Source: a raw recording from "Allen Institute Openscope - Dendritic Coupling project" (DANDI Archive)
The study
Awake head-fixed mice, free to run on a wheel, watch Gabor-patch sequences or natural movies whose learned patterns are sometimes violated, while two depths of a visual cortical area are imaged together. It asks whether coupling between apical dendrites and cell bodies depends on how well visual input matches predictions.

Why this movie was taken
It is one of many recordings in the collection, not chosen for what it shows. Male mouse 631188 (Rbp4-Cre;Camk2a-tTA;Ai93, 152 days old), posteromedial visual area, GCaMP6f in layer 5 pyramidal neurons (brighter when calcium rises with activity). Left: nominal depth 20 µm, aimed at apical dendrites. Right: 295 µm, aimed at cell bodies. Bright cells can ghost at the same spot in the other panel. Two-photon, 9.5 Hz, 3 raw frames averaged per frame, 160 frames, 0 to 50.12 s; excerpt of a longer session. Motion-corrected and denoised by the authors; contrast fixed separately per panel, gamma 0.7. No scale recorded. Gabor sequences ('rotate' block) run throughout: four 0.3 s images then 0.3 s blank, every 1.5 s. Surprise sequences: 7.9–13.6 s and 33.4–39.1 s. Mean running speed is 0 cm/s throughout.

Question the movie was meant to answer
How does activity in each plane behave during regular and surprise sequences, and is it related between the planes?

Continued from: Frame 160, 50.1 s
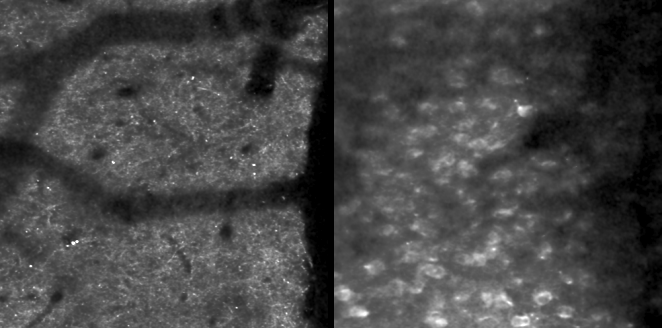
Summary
Layer 5 pyramidal neurons gather local and feedforward input around their cell bodies and, from other work, much long-range feedback in their apical tufts. Tuft calcium spikes and back-propagating action potentials can couple the two compartments. In this stationary mouse, strong somatic firing was sparse. Single somata produced brief GCaMP6f transients, probably short spike bursts, for example at 2.2, 2.5–2.8, 24.0, 26.2, 38.1, 39.4 and 46.7 s. Two neighbours fired together at 3.8 s, and one ringed cell fired strongly at 42.2 s.

Around this ran shared population events. At about 2.2, 3.8, 8.8, 14.5, 19.5, 25.2, 38.1, 44.4 and 49.2 s many tuft-layer sites and several deep profiles brightened together, with very few dimming. Local tuft-layer signals also occurred: along a beaded process (10.7 s), at the hub of radiating processes (25.2–25.5 s), and repeatedly in one small patch. The neuron beside the dark vessel stayed bright but waxed and waned.

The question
Partly. Activity in the two planes is related at the level of the population. After the first 6 s, the number of brightening sites per frame correlated at about 0.7 between planes once uniform gain was removed, and about 0.6 when overlapping sites, possible ghosts, were excluded; time-shifted data never exceeded 0.3. Two other recordings of this project behaved similarly. Common input or a shared network state could explain this. No dendrite was traced to its soma, so coupling within single neurons remains untested.

A surprise effect is not resolved. Shared events came in regular sequences (2.2, 3.8, 14.5, 19.5, 25.2, 44.4, 49.2 s) and in surprise blocks (8.8, 38.1 s), with no consistent phase. The 8.8 s rise began before the first unexpected image was due. The beaded process at 10.7 s and the event at 37.8–38.1 s followed one, but other violations drew no such response. Violation times rest on the assumption that the fourth image is replaced.

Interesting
1. Tuft-layer sites and somata repeatedly became active in the same frames. The coincidence is well supported, and uniform gain, one-plane refocusing and same-spot ghosting do not explain it; residual axial motion or scattered light could add to the diffuse part. Its cause is open. Pupil and face video, plus faster imaging of traced tuft–soma pairs, would separate arousal from true dendritic coupling.

2. The shallow patch beside a small dark hole flashed at 10.4, 15.1, 20.5, 30.9, 43.5, 44.4, 45.7 and 49.2 s, with weaker rises at 35.6–37.5 s. These spread from 0.3 to 1.2 s into the sequence, so image preference is not supported. Calcium events confined to single tuft branches are rare in primary visual cortex [PMC6974354], so an axon or spine cluster is a serious alternative. Tracing the process would decide.

3. The neuron beside the dark vessel stayed unusually bright, yet fell by about a third between 0.6 and 4.7 s, recovered by 8.8 s, declined again by 16 s and rose briefly at 43.5 s. Varying firing on top of strong expression is likely; slow focus change near the vessel could contribute, and poor health is possible. Cell-attached recording and a calcium-insensitive marker would separate these.

